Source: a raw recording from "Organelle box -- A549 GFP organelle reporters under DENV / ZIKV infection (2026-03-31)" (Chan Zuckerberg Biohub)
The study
Live human A549 lung adenocarcinoma cells, each well carrying one GFP-tagged organelle marker, were imaged in 3D every 6 h on a spinning-disk confocal under four conditions: two uninfected replicate wells, Dengue virus and Zika virus.

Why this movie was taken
It is one uninfected control field (well A6) of a collection made to follow organelles with and without infection; nobody chose it for what it shows. Left panel: GFP-tagged RAB11A, a marker for recycling endosomes, as a maximum projection that may not span the cells' whole depth, shown with gamma 0.7 and fixed contrast; the brightest parts can saturate. Right panel: label-free phase of the same field, one plane, reconstructed from brightfield. Scale 0.352 µm per pixel. There are only 4 frames, at 0, 6, 12 and 18 h after the first; in infected wells filming began a few hours after virus was added. Cells can move, divide or detach unseen between frames. No correction for bleaching, drift or focus was added. The machine-predicted nucleus and membrane channels are not shown.

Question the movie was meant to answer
Without virus, how do the RAB11A signal, cell shape and cell number compare across 18 h, as a baseline for the infected wells?

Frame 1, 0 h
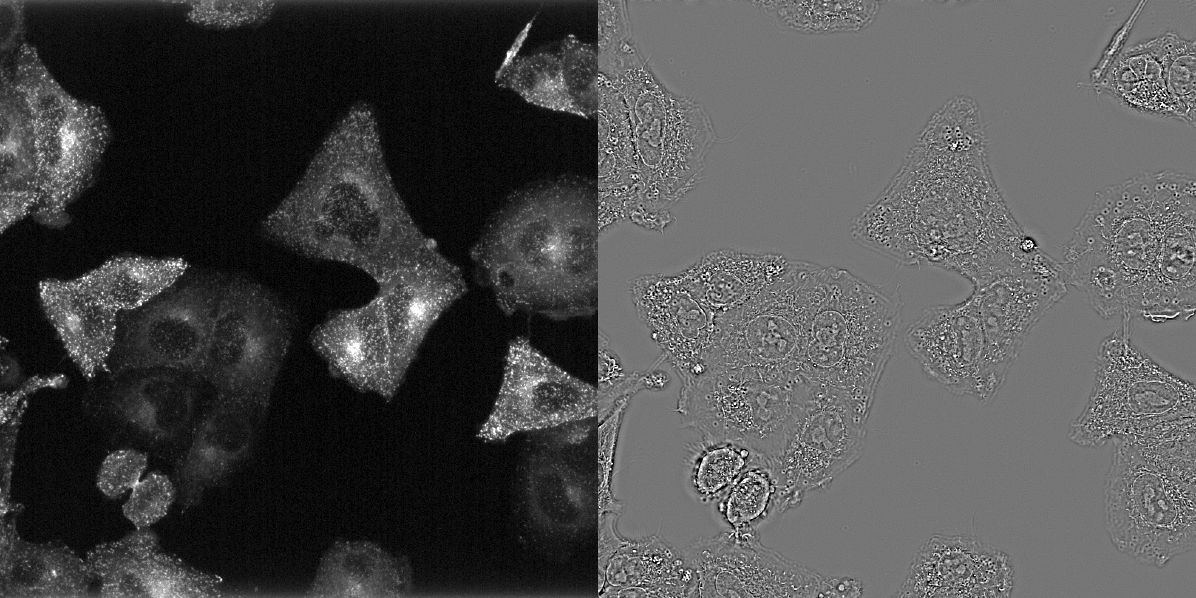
These A549 lung carcinoma cells are recycling membrane through endosomes marked by RAB11A, a small GTPase. In its GTP-bound form, RAB11A recruits effectors that return internalised receptors and lipids to the surface. In many cell types, dynein gathers these endosomes near the centrosome, while other motors carry vesicles outward. Flaviviruses enter by endocytosis and leave by secretion, and in infected cells virions co-fractionate with RAB11-positive membranes on their way out [PMC7564011], so this uninfected well provides the baseline for any redistribution.

The cells are attached and spread in small islands with open substrate between them. RAB11A sits on scattered puncta reaching the cell edges. Two small adjoining cells also concentrate it in one compact patch beside each nucleus, about three times their typical signal and probably the pericentrosomal recycling compartment. The large cell joined to them gathers it more loosely, as an arc hugging one side of its nucleus, with many puncta elsewhere. Puncta over the nuclei probably lie above or below them, since this is a projection. Some cells in the central island are much dimmer than their neighbours, suggesting uneven marker expression, though cell thickness may contribute.

The population is proliferating: two rounded, phase-bright cells touch with RAB11A signal at their junction, as expected of sisters in late cytokinesis, when RAB11 endosomes are known to deliver membrane to the intercellular bridge.

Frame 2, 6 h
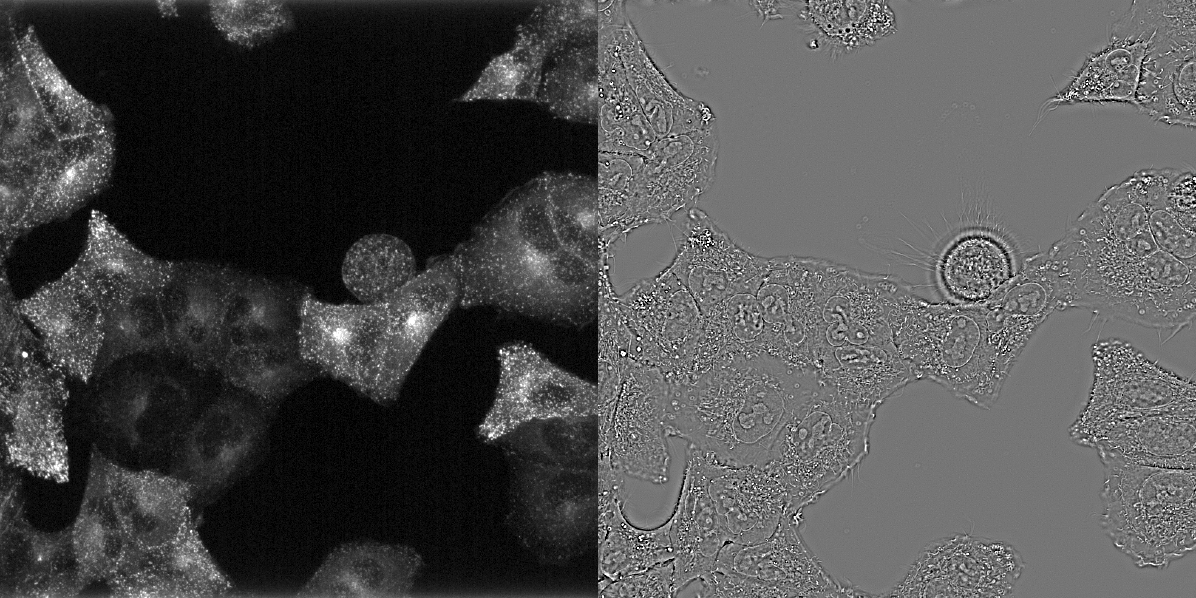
The uninfected cells keep proliferating, and their islands are joining up. The large cell has probably rounded up for mitosis: where it was spread, a smooth sphere about 25 µm across now sits against the two small cells, with fine retraction fibres radiating onto the substrate it vacated. Those fibres and the absence of blebs argue against death, though no chromosomes are visible to confirm mitosis. Its RAB11A puncta fill the sphere almost evenly, and the arc that hugged its nucleus at 0 h is gone. That fits release of recycling endosomes from the centrosome region in mitosis: in HeLa cells the RAB11 effector FIP3 is cytosolic in metaphase and returns to membranes around the centrosome in anaphase [PMC3310825]. Projecting through a thick sphere may also even out the signal.

In the dim island, two upper cells have apparently become four smaller ones, each with a faint juxtanuclear RAB11A patch, as if both had divided and the daughters had reassembled their recycling compartments. Two of the daughters have deeply lobed nuclei. They remain dim, supporting inherited differences in marker expression. The earlier rounded sisters are gone as such; they probably respread among the neighbouring flat cells, although the 6 h gap prevents tracing them.

The two small cells keep their bright patches while now contacting the central island, so moving and making contacts has not dispersed their recycling compartment.

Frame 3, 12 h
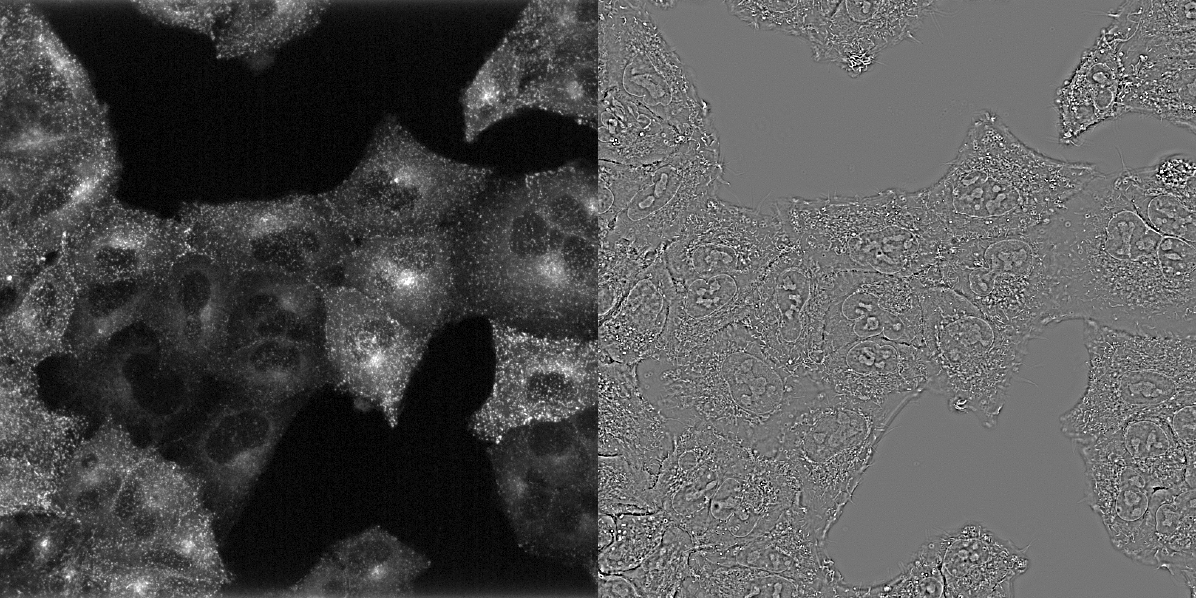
The rounded cell has very probably completed mitosis. The sphere is gone, and two flat cells with nearly identical, intermediate RAB11A levels, also close to those of the large cell before it rounded, now line the upper edge of the central island. The six dim cells and the two small bright ones can all still be accounted for, so this pair is best explained as its daughters, which strengthens the mitotic reading over death. Each now has a RAB11A patch beside its nucleus, almost three times the cell's typical signal, which the sphere lacked and which is more compact than the arc in the flat mother. The daughters have probably regathered recycling endosomes around their own centrosomes as interphase microtubules reformed. Recycling may also supply membrane and integrins for their spreading, though trafficking itself is not resolved here.

One daughter has spread over bare substrate and helps join the central and right-hand islands. A dim cell below the brightly punctate cell at the right margin has probably divided too, since more, smaller dim cells now occupy its place. The small bright cells keep their compact patches and the central dim cells stay dim despite these new contacts. Nuclei look more sharply excluded from the signal, which may reflect flatter cells or a shifted projection depth.

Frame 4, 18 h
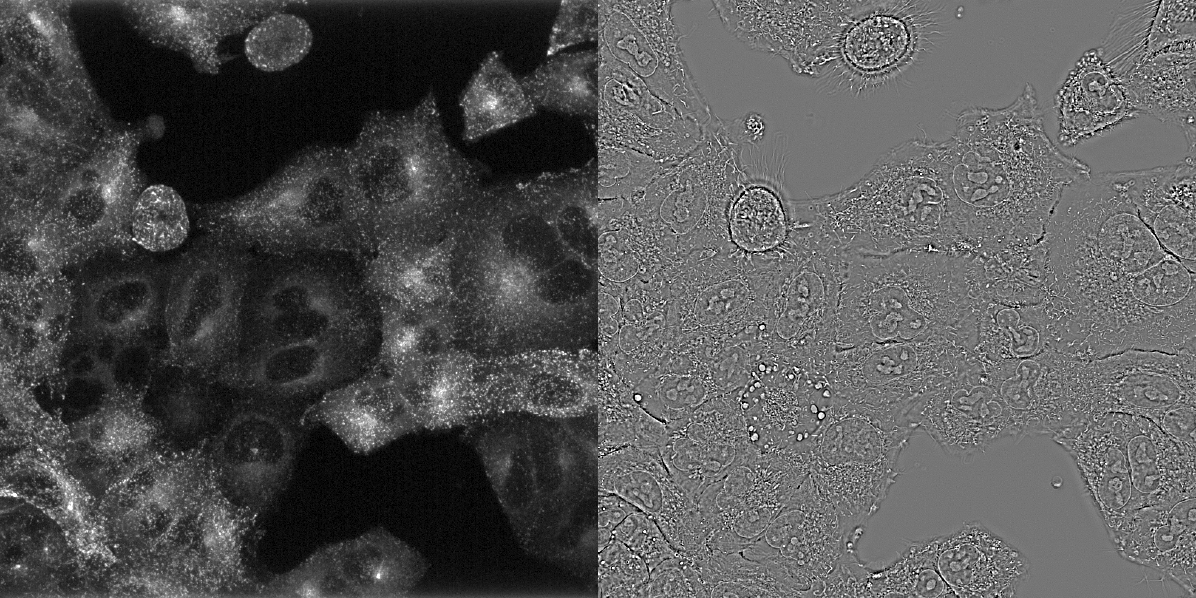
The uninfected cells are still dividing, and recycling compartments re-form after division. The two small bright cells have probably each divided: four smaller RAB11A patches now occupy their region. Three of them lie beside a clearly outlined nucleus, lobed or kidney-shaped, with patches tucked against the nuclear indentation in at least two, as expected if the endosomes are gathered around a centrosome there; the uppermost cell's nucleus is not resolved. Similar brightness and position support this lineage, although the divisions fell between frames. The lower daughters have spread across bare substrate to meet the brightly punctate cell on the right, which now has hardly any juxtanuclear concentration, so dense clustering is not universal even without virus.

Two other cells have rounded, one near the upper island and one at the upper-left edge of the central sheet. Both have dispersed RAB11A puncta, no compact patch and fringes of retraction fibres, as in the earlier probable mitosis; chromosomes are again not visible.

The dim cells remain dim. The lower-left one has probably divided as well: its single large nucleus is gone, and two smaller nuclei, just as unusually dark in the RAB11A channel, lie beside its former place. On the rest of that territory is a dim body, roughly 25 µm across, with a ring of phase-bright droplets, perhaps lipid or vacuoles, around a diffuse RAB11A haze. No nucleus is resolved in it, so it could be a cell with its nucleus out of the plane, a stressed cell or a fragment. Infected wells must therefore be compared against cell-cycle changes and this cell-to-cell variation.

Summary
RAB11A marks endosomes that return internalised membrane and receptors to the cell surface. In these uninfected A549 cells the endosomes form scattered puncta, often with a patch beside the nucleus that is probably pericentrosomal. Over 18 h this arrangement appears to follow the cell cycle while the population grows.

At 0 h the cells form separate islands, two rounded sisters are still joined, and the large upper cell holds part of its RAB11A in a loose arc beside its nucleus. By 6 h that cell has probably rounded for mitosis, the arc gone and its puncta filling a sphere ringed by retraction fibres, while two dim cells have apparently become four. At 12 h two flat cells, probably the sphere's daughters, each have a patch beside the nucleus. By 18 h the two small bright cells have probably become four, each with a patch, the lower-left dim cell has probably divided, and two more cells have rounded. The islands have merged into a sheet around remaining gaps. All divisions fell between frames, so lineages are inferred.

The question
The movie answers partly. RAB11A remains punctate in all four frames, with no lasting field-wide redistribution. In the best-followed lineage its peak is about 2.2 times the cell's median before rounding, 1.2 in the sphere and 2.8 to 2.9 in the probable daughters; the two cells rounded at 18 h also lack patches. A thick rounded cell may blur a patch in projection. Signal differs more between cells than between times, and dim cells stay dim. Cells change from spread islands to a more continuous sheet, apart from temporary rounding: RAB11A-labelled cells cover about 51%, 56%, 71% and 80% of the field at 0, 6, 12 and 18 h. Seven central cells at 0 h (four dim, two small bright and the large one) probably gave at least thirteen by 18 h. Whole-field number clearly rises but cells cross the edges. One field, uncorrected intensity and incomplete depth prevent a quantitative baseline.

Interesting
1. The large right-hand cell appears to hold two nuclei beside one RAB11A cloud in all four frames, so the state predates filming and lasted 18 h without a visible division. A RAB11A-lined border separates it from its edge neighbour, but no comparably bright border lies between the two nuclei. Failed cytokinesis with clustered centrosomes could explain this, as could cell fusion or unresolved borders; blocking FIP3 from binding RAB11 is known to raise binucleate cells [PMC3310825], but nothing here shows such a defect. Moderate confidence in the shared cloud, low in its cause. Membrane, DNA and centrosome labels with faster imaging would test it.

2. The brightly punctate right-hand cell never forms a dense patch, despite spreading and new contacts. It has only a loose juxtanuclear enrichment at 0 to 12 h, about twice its median signal against about three times in the patch-bearing cells, and hardly any at 18 h. High expression, altered microtubule transport or a different recycling state could keep its endosomes dispersed. Moderate confidence in the pattern, low in the cause. Endogenous RAB11A and tubulin staining, and transferrin recycling, would separate these.

3. A dim body with a ring of phase-bright droplets and no resolved nucleus appears at 18 h on ground held by the lower-left dim cell at 12 h. It could be a cell with lipid storage, vacuolation or early stress whose nucleus is out of the plane, or a fragment left by an uneven division. High confidence in the droplets, low in their identity and in the body's origin. DNA, lipid and lysosome dyes with a death reporter would test this, and matter because flaviviruses are known to alter lipid metabolism.

